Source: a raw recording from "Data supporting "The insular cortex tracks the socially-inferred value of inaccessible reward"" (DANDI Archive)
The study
Male mice learned that a cue predicts a chocolate milkshake. On separate days the cue was given with the reward out of their reach while three, one or no other mice could get it; each session was followed by innocuous and painful stimuli. The authors ask how the anterior insular cortex represents a reward only others can reach, and whether exclusion changes responses to pain.

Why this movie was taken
It is one of many recordings, collected to compare insular activity across these conditions. This is a one-mouse exclusion session (one other mouse can get the reward). Awake wild-type C57BL/6J male Cage19-M1, highest social rank in its cage. Head-mounted one-photon miniscope through a GRIN lens; GCaMP7f brightens when neurons are active. Left: fluorescence. Right: dF/F in the same field, against each pixel's 25th percentile in this clip (black -5.0%, white +50.8%). The clip covers 0 to 59.7 s, from 14.7 min into a 55 min recording; 200 frames, about 0.3 s apart, each averaging 3 raw frames. Cue times and scale are unknown. The stored movie was motion-corrected and apparently spatially filtered: dF/F is only relative, and dark halos may be artefacts. The clip was not chosen for its content.

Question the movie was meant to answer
Does calcium activity in the anterior insula change during a one-mouse exclusion session, and if so where in the field and when?

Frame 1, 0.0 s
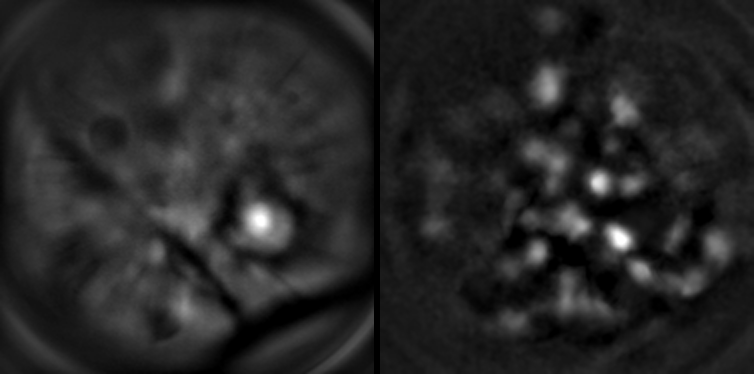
The anterior insular cortex is already active as the clip opens, with a scattered subset of its neurons carrying raised calcium. This region combines taste, visceral, pain and social signals, and its neurons communicate by spikes. Each burst opens voltage-gated calcium channels, and GCaMP7f brightens as it binds the incoming calcium, then dims as pumps clear it. The signal therefore reports recent firing, smoothed in time. The session asks whether this population represents a reward that a cagemate can reach and this dominant male cannot.

About twenty compact, soma-like patches stand above their own baseline in dF/F, mostly in the central and lower field. Two neurons are strongest, one near the centre and one beside the brightest raw cell. The flank across the dark, vessel-like line is quieter but not silent, because several of the lower patches, raised about 20-28%, lie on it. That line is probably blood absorbing light. The brightest object in raw fluorescence is nearly dark in dF/F, so it is not above its usual level now; it probably has high resting calcium or heavy indicator expression. Blurred patches may combine several cells or out-of-focus neuropil.

So many cells being raised together could reflect a shared drive, such as arousal, movement or a cue, or ordinary ongoing firing. One frame, with cue times unknown, cannot separate these.

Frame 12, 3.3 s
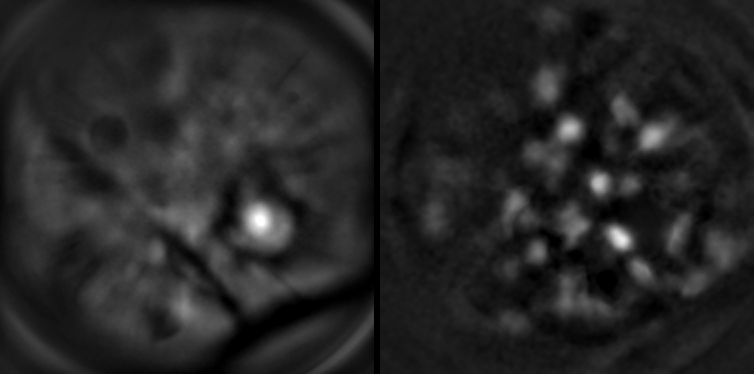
The insula's active population is partly changing its members: most neurons raised at the start are fading while a few others switch on. One neuron above the central cluster climbs from barely visible to among the brightest by 3.3 s, and a second, on the side away from the vessel, follows from about 1.2 s. A weaker patch left of centre also rises late. GCaMP7f can rise within a fraction of a second, so these two-second climbs probably reflect repeated or accelerating spikes rather than one brief burst.

The upper patch, the paired neighbour beside the central neuron and the cells near the lower right edge dim gradually. Their firing may be tapering, or calcium may be leaving these cells slowly, since the indicator itself is a calcium buffer (PMC7606991); a smooth decline cannot tell these apart. The two strongest neurons weaken only by about a fifth, which fits either continued spiking or slow clearance.

Simultaneous rises and falls argue against one uniform drive or a brightness shift, though a shared earlier event could be waning. Without cue times, the newly active cells cannot be tied to the reward.

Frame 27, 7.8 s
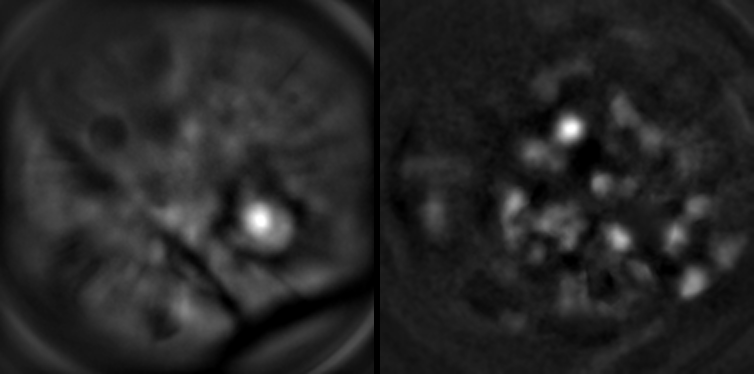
The insula keeps handing activity from one set of neurons to another, with individual cells following separate time courses. The neuron above the central cluster keeps gaining calcium until about 6.3 s, when it reaches roughly 58% above baseline, and has already lost about a tenth of that by 7.8 s. A six-second climb suggests spiking that built up over seconds and has now eased. The neuron away from the vessel that rose with it fades steadily from 3.3 s, so their shared onset did not mean a shared duration.

Toward the lower right, one neuron peaks near 5 s and eases, the edge cell that was dimming earlier brightens again, and a third appears only by 7.2 s. The patch left of centre spreads into several lobes after 6.3 s, probably from neighbouring cells or neuropil joining in. The two initially strongest neurons continue to decline.

Such staggered timing suggests mixed inputs or local recurrent activity rather than one common pulse. The darkening beside the brightest cell may be a filtering halo, so it is weak evidence for inhibition.

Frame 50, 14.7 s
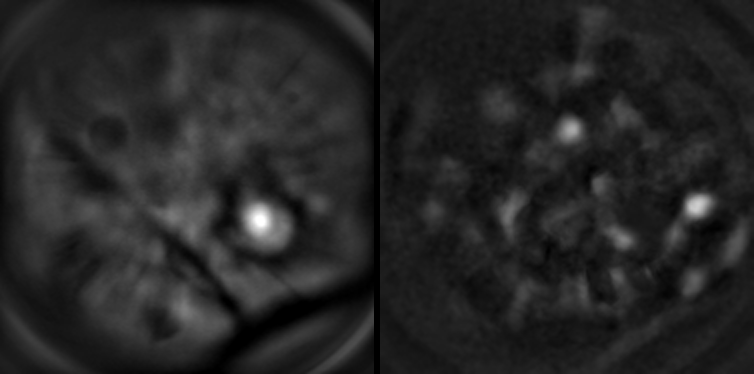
The insula's activity is narrowing: most of the neurons that led earlier are winding down while one near the right margin takes over as the strongest. That cell makes a small rise near 8 s, slips back by 10 s, then climbs steeply by 12.3 s and stays high to 14.7 s. It also becomes visible in raw fluorescence, which supports a real calcium rise. Its stepwise climb suggests successive bursts of spikes rather than one.

The upper neuron continues the decline it began after 6.3 s, from about 50% to 30% above baseline. The lower-right cell dims too, as does the central patch, which nearly merges into the background. The neuron below centre pauses near 10-11.7 s before weakening again. These declines last several seconds, so spiking is tapering or calcium is clearing slowly, and the traces alone do not decide between them.

Across the vessel, where the patches raised at the opening have faded, a diffuse patch rises near 10 s and fades. Faint patches also appear toward the top late on. A shared drive may be waning, but the margin neuron's opposite course points to separate input. Neither can be tied to the cue or exclusion.

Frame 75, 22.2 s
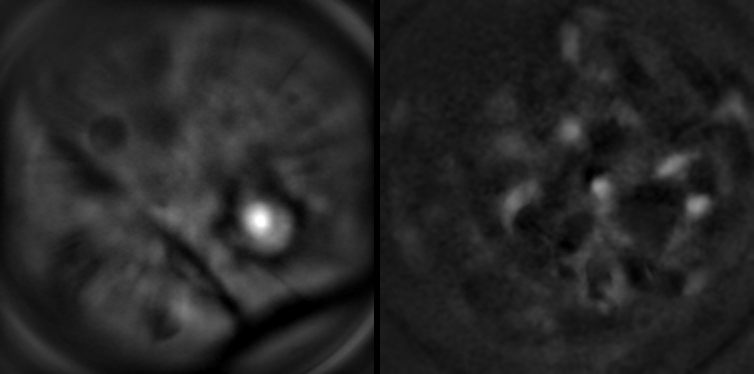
The insula is recruiting new members and recalling old ones, so the narrowing seen earlier was a passing phase. The right-margin neuron reaches its highest calcium near 15.9 s, then declines over about six seconds. As it peaks, an elongated source just above it switches on, becomes strong by 17.1 s, peaks near 18.3 s and then fades. It may be a soma partly shadowed by vessels, or a dendrite, and the dark bands beside it may be filtering halos.

The central neuron that was one of the two strongest at the opening fires again, roughly doubling its signal between 17.1 and 18.6 s. That speed suits a burst of spikes, and the slow decline to 22.2 s resembles the other cells' declines, so it need not mean continued firing. A source toward the top jumps within about a second and a half, peaking near 18.9 s. The patch left of centre weakens, then returns by 21 s with a shifted outline, probably a different mix of neighbours. The upper neuron keeps dimming.

These staggered onsets could reflect local connections or separate inputs; the order alone does not show that one cell drives another, and none can be tied to the cue.

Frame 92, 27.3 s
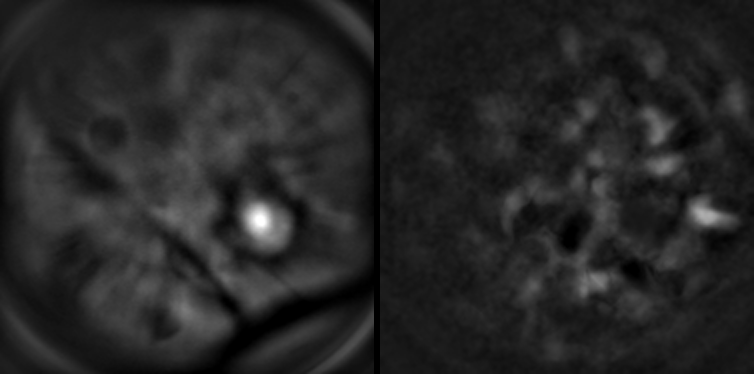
The insula's activity is regrouping on the side toward the right margin, where neighbouring sources strengthen in turn. The right-margin neuron stops declining by 23 s and stays level. An adjoining source on its outer side rises by 24 s and again from 26 s, and becomes the strongest in dF/F by 27.3 s, with a faint counterpart in raw fluorescence. The apparent recovery is therefore mostly a neighbour or process joining in. The elongated source above dims to about 24 s and recovers only slightly, while a separate patch at its inner end comes on by 23.1 s and strengthens by 26.1 s. From about 25 s an irregular source switches on beside them, overlapping the site of the neuron that rose at 3 s, so that cell has probably fired again.

The upper and central neurons meanwhile fade over several seconds, while a lower patch rises late. A broad haze above centre swells near 24.6 s and wanes, probably neuropil or out-of-focus cells.

The clustered rises could reflect shared local input, though scattered light may exaggerate their overlap. The deepening dark spot below centre lies over a site that was raised at the opening, so falling activity there contributes; whether inhibition does is unproven.

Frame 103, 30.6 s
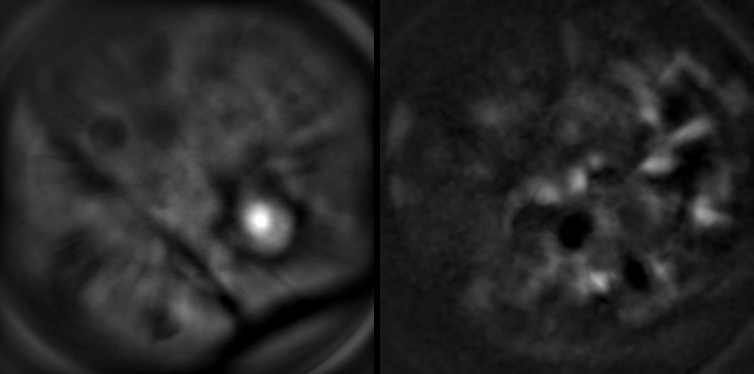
The insula passes activity between neighbouring cells near the centre, while several sources toward the right margin rise and fall in their own order. A small central source peaks near 28.5 s and fades. The cell beside it rises from about 28.8 s and keeps strengthening to 30.6 s, along with the patch left of centre. Compact, staggered rises fit separate bursts of firing. A lower-right source comes on by 28.5 s and is easing by 30.6 s. Near the right margin, the outer source slowly dims after 28 s while the original neuron holds level.

Above them, the patch at the inner end of the earlier elongated source peaks near 29.4 s at about 36% above baseline as a new oblique streak grows beside it from 28.8 s. Static landmarks move by less than about a twentieth of a cell's width, which could change brightness here by only a few percent, so cells or dendrites becoming active are the likelier cause. A change of focus or vessel calibre is not excluded. Thin curved streaks farther up and the strip at the opposite edge are weaker and stay uncertain. Dark bands alongside resemble the troughs around other bright cells, probably filtering halos. The dark spot below centre deepens, still without proving inhibition.

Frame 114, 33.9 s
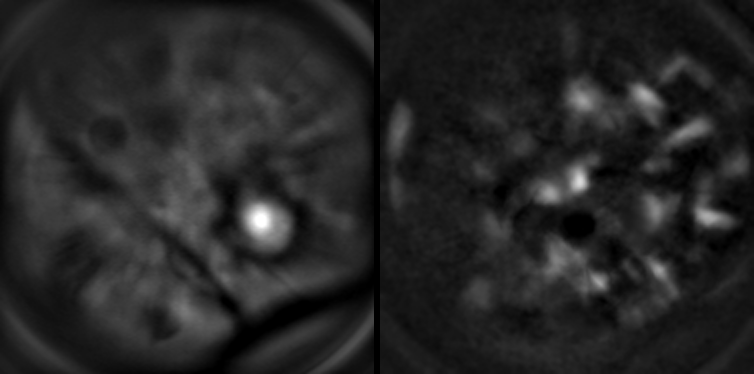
The insula is adding active cells at several separate sites while neurons near the centre keep their calcium high. Above centre, diffuse signal builds slowly from about 31.8 s, then sharpens into a bright, compact source between 33.3 and 33.9 s. This fits a neuron starting a burst within weakly active neuropil or out-of-focus neighbours. A source farther toward the margin strengthens over the whole interval and gains a faint raw counterpart. A broad patch rises by 32.4 s and holds on the flank of the brightest raw cell, whose own core gains about 5%; that is a small percentage of a very large baseline, so the cell itself or a neighbour over it may be firing. The central neuron brightens until about 33.9 s. The outer right-margin source recovers by 33.3 s, while the original margin neuron keeps fading.

The inner patch above them fades while the oblique streak peaks near 32.4 s and then eases. The dark lower-right spot fills in by 32.7 s, at a site that was raised at the opening, so a neuron there has probably resumed firing. The whole field shifts slightly near 30-33 s, but by far too little to produce these changes. The dark spot below centre, also over a formerly raised site, is near its deepest.

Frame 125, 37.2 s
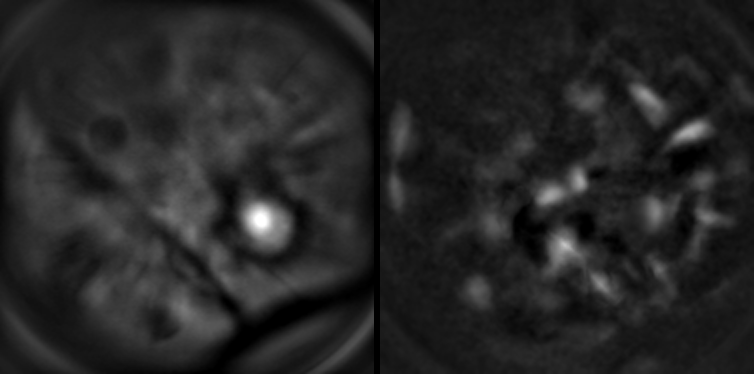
The insula shifts activity again: neurons above centre and at the right margin wind down while a source beside the vessel becomes the strongest in the field. That source, below the dark spot, climbs from about 16% to 38% above baseline between 33.9 and 37.2 s, a rise of seconds that suggests repeated spiking. The neuron above centre stays bright to about 34.5 s, then fades over nearly three seconds, so its burst was short. The right-margin source also weakens, as do the lower-right cells. The central neuron dims while its left-hand neighbour holds and draws level by 37.2 s, fitting separate spike trains. Across the vessel, a source that was already faintly raised peaks near 36.6 s. The brightest raw cell's core peaks near 36 s at about 8%, together with the patch on its flank.

The oblique streak dims until 35.4 s, then rebounds from about 20% to 34% as a dark band deepens beside it, and a curved line flares briefly below the right-margin source. Tissue motion is too small to explain a rebound of that size, so renewed activity in the same cell or process is likelier, with the band as its filtering halo. The curved line is too weak and brief to assign. The dark spot below centre shrinks as darkness deepens to its left.

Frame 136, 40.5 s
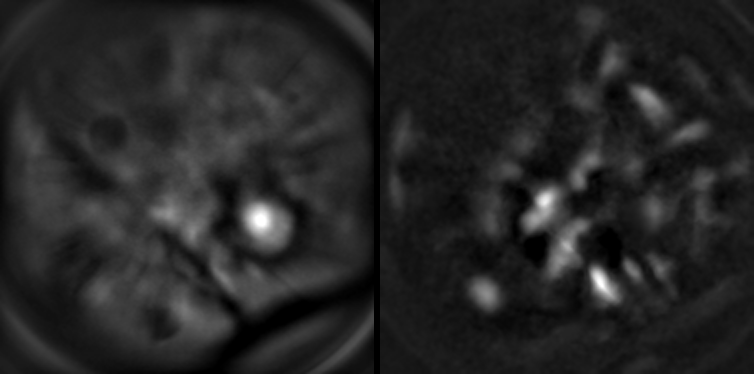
Several separated insular neurons strengthen close together in time, the most visible clustered rise since the opening. From about 38.4 s, the neuron left of centre, a lower-right neuron and the cell across the vessel all gain calcium, and all are still bright at 40.5 s. The first two brighten faintly in raw fluorescence too. From 39 s a second lobe joins the left-of-centre neuron, probably a neighbour, a second lower-right neuron rises, and so does the source above centre. Climbs lasting about two seconds suggest repeated spiking. Overlap across distant sites could reflect a shared input such as arousal, movement or a cue, but clusters this tight are also expected by chance among so many independently timed cells.

Firing is not uniformly raised: the small central neuron dims, and another lower-right source peaks near 38.4-39 s, then eases. Faint patches appear toward the top from 39 s. The oblique streak fades with its dark band.

Below centre, the dark spot fills because a neuron at that site becomes active again, reaching about 17% above baseline by 40.2 s. A separate dark area opens farther toward the brightest raw cell, beside the rising lower-right neuron, and is probably a filtering halo; it does not show inhibition.

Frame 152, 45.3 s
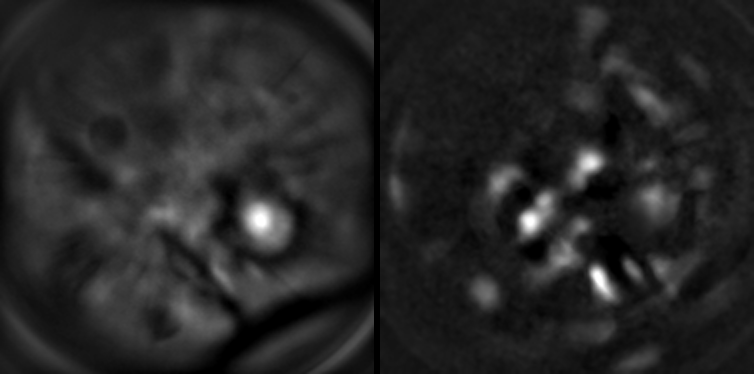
Insular activity is passing between close neighbours, and the clustered rise at 40.5 s breaks up into separate courses. In the pair left of centre, one cell fades while the other climbs, overtaking it by 42.9 s and becoming one of the strongest by 45.3 s. This supports two neurons with separate spike trains. A source above centre strengthens until about 42.9 s, pauses, and starts climbing again by 45 s, which needs new spikes and not just slow decay. The neuron at the former dark spot peaks near 42.6 s and eases.

The strong lower-right neuron dips by 42.6 s, then recovers well past its earlier level, suggesting renewed spiking. The source farthest toward the margin in that group peaks as it dips, then wanes, while the cell between them slowly declines. The cell across the vessel dims only slightly, and a patch at the far left of the cluster rises from about 41.4 s.

The second dark area, between the lower-right neurons and the brightest raw-fluorescence cell, is largest near 42 s and then shrinks. A broad patch on that cell's flank rises from about 43 s. Tissue displacement is too small to give the patch's rise, so activity in or over that cell is likelier; the dark area is probably a filtering halo.

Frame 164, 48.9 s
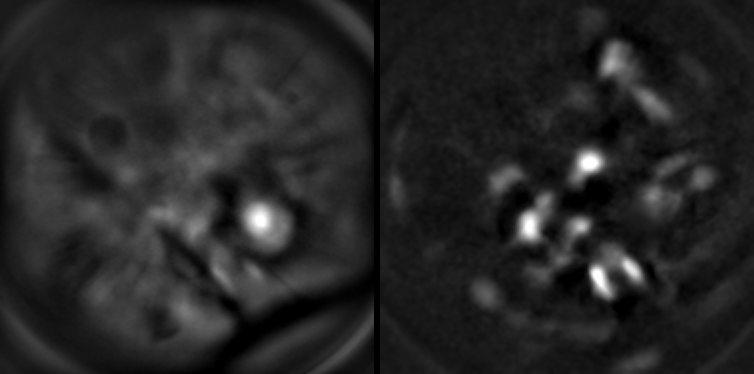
The insula keeps its strongest cells active while recruiting others near the lower right and toward the top of the field. The neuron above centre gains calcium until about 47 s and stays high, and the leading cell left of centre remains bright, so both are probably still spiking. Beside the strong lower-right neuron, the nearer of its two companions climbs from about 46.5 s to approach it by 48.3 s, with a raw counterpart, suggesting a new burst. The farther companion, which peaked at 43 s, keeps fading, so these are two cells with different courses. Toward the top, a source builds from 46.5 s while the elongated one below it changes little, fitting separate input. Below centre, the neuron at the first dark spot rises again after 47 s as the broad patch beneath it fades. The cell across the vessel dims.

The second dark area fills in by 47 s and turns faintly bright beside the climbing lower-right cell, so activity there or scattered light from that cell is the simplest reading. The broad patch on the flank of the brightest raw cell eases only slightly. Near the right margin, the elongated source first seen near 17 s and a compact patch begin to appear only after 48 s, too late to interpret firmly.

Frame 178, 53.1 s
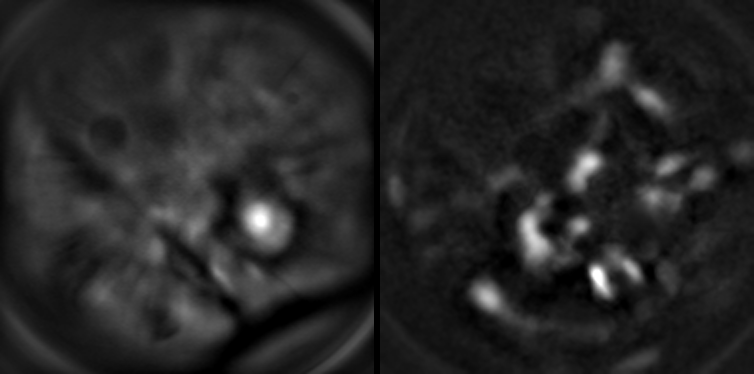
The insula is handing activity to neighbouring cells again, this time left of centre and across the vessel. The leading left-of-centre neuron loses calcium from about 49.5 to 51.6 s. A source just below it, at the edge of the vessel, then strengthens until about 53 s and gains a raw counterpart, fitting a neighbour starting to fire. The cell across the vessel reverses its dimming, climbing from about 50.5 s to more than double by 52.5 s, probably with renewed spiking. These overlapping rises could share input, but the overlap alone does not show it.

The neuron above centre dims gradually as a lobe below it grows late; this is the site of the central neuron that was strong near 33 s, probably firing again. The strong lower-right neuron surges to about 70% above baseline near 51.9 s while its partner weakens, so their activity is separating again.

Near the right margin, the elongated source seen near 17-20 s returns with the same outline and peaks near 50 s together with a patch at the field's edge, while the compact patch between them dips and recovers. A repeat at the same place and shape fits renewed activity in one cell or process, and tissue motion is far too small to cause it. The edge patch is less certain.

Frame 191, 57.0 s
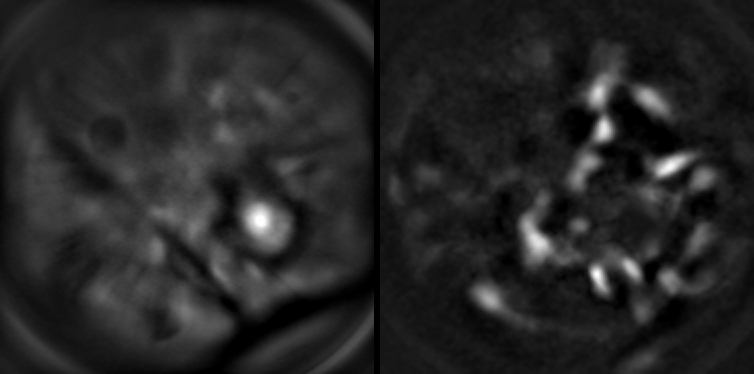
The insula is recruiting two neighbouring sources between the neuron above centre and the top of the field as that neuron winds down. The nearer one emerges by 53.7 s and climbs until 57.0 s. The other strengthens from about 54 s on the lower side of the top source, whose original part dims. Both gain compact raw counterparts, which supports new firing, and climbs of three to five seconds suggest repeated spikes. The elongated source beside them stays nearly steady until 56 s, then brightens a little, so the drive looks selective at first. Darkness deepening on either side is probably a filtering halo rather than inhibition.

Elsewhere, the strong lower-right neuron, the small source below centre and the cell across the vessel dim slowly. The lower left-of-centre neighbour gains until about 55.5 s, reaching about 50%, and then eases.

Near the right margin, the elongated source weakens until 54.3 s, then brightens strongly, from about 18% to 49% above baseline, with a raw counterpart and the same outline as in its earlier episodes. Tissue movement is too small to produce this, so a third bout of firing in the same cell or process is the likelier reading. Fainter curved patches along the margin remain uncertain.

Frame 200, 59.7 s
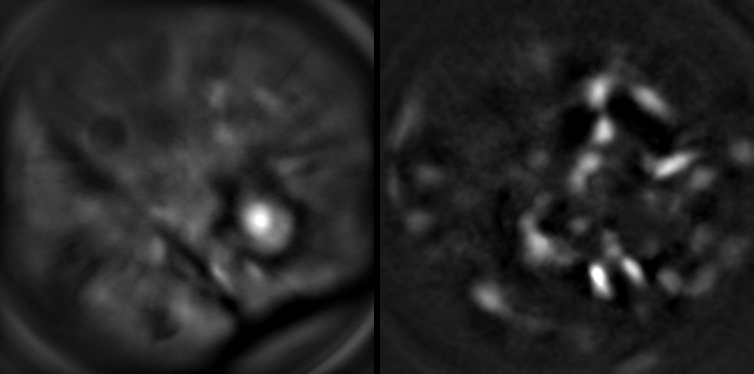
The insula ends the clip still exchanging active members: firing is renewed at the lower right while the left-of-centre neighbour and the cell across the vessel lose calcium. The strong lower-right neuron reverses its slow dimming by 57.6 s and keeps climbing to the end, probably with new spikes, while its partner rises with it and then eases by 59.7 s. A small source just above them emerges near 57.9 s and persists, perhaps a neighbour being recruited. The two sources toward the top mostly hold, and the neuron above centre stops declining and recovers a little.

Near the right margin, the elongated source fades after about 58.8 s and the curved patches weaken, as a strip at the opposite edge brightens faintly. The elongated source's loss is several times larger than tissue motion could give, so it more likely reflects falling activity, and the strip is too faint to pair with it. A weak far-left patch appears by 57.9 s, but it is too near that edge to call firing.

Across the minute, activity changes mainly around the centre and lower right, with repeated episodes at the right margin, in staggered episodes lasting seconds. Without cue times, none can be attributed to exclusion.

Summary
Anterior insular neurons fire in changing combinations. Spikes admit calcium and GCaMP7f reports it, but signals here fall slowly, typically losing half their height in three to four seconds. Climbs and renewed rises are therefore better evidence of firing than slow declines. About twenty patches were raised at 0 s, mostly central and lower. Many waned by 14.7 s as a neuron near the right margin became strongest, peaking near 15.9 s. At 22.2 s the active set was sparse, mixing newcomers with survivors, including a central neuron that refired near 18 s. Around 28-34 s, sources near and above centre rose in turn, and by 37.2 s one beside the vessel led. From 38.4 to 40.5 s, separated cells left of centre, at the lower right and across the vessel strengthened together, then diverged. By 48.9 s a neuron above centre, one left of centre and a lower-right pair dominated. Two sources toward the top joined from about 53.7 s, and the lower-right pair strengthened again near 57.6 s. This mix suggests selective or local inputs; the clustered rises are no tighter than chance timing would give.

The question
The movie answers this partly. Calcium activity does change during this part of the exclusion session. The clearest changes lie around and above the centre and at the lower right: compare 0.0, 22.2, 33.9, 48.9 and 59.7 s. The flank across the vessel changes less, through patches at the opening, an intermittent cell from about 38 s and a source at the vessel's edge after 51 s. An elongated source near the right margin fired in episodes near 18, 50 and 58 s with the same outline. Tissue moved by less than about a twentieth of a cell's width, too little to explain it, though focus or vessel calibre could still affect fainter streaks. The movie does not show that exclusion causes any change: it has no cue times or behaviour. A clip from the same mouse during stimuli after a tone-only session, and one from another excluded mouse, show similarly staggered activity and slow decays, so shifting membership alone does not mark exclusion.

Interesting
1. Close neighbours alternate. Left of centre, one cell fades as another rises (40.5-45.3 s), and the lower-right pair separates and rejoins (48.9-59.7 s). Different inputs or local competition could explain this. I am moderately sure that the courses differ, but not of the mechanism. Source extraction, then two-photon imaging with interneuron silencing, would test it.

2. Calcium falls far more slowly than the indicator need impose: GCaMP7f lost half its signal in about 0.3 s after brief visual responses in flies (PMC10060165), yet the clear episodes examined here took two seconds or more. Firing may taper through recurrence or prolonged input, or calcium may clear slowly from indicator-loaded cells. The neuron above centre, which climbs again near 45 s, is the best case for sustained firing. Simultaneous electrophysiology would separate these.

3. The brightest raw cell is not a fixed landmark. It is about three times brighter than its surroundings here, but the same place is ordinary in the same mouse's tone-only test. It also gains about 8% near 36 s, which on so large a baseline is comparable in absolute terms to many neurons' rises. Tonic firing, unhealthy calcium loading or a different focal plane could explain it. I am confident of the difference, but unsure why. Tracking it across sessions on unfiltered data, with histology, could distinguish these.

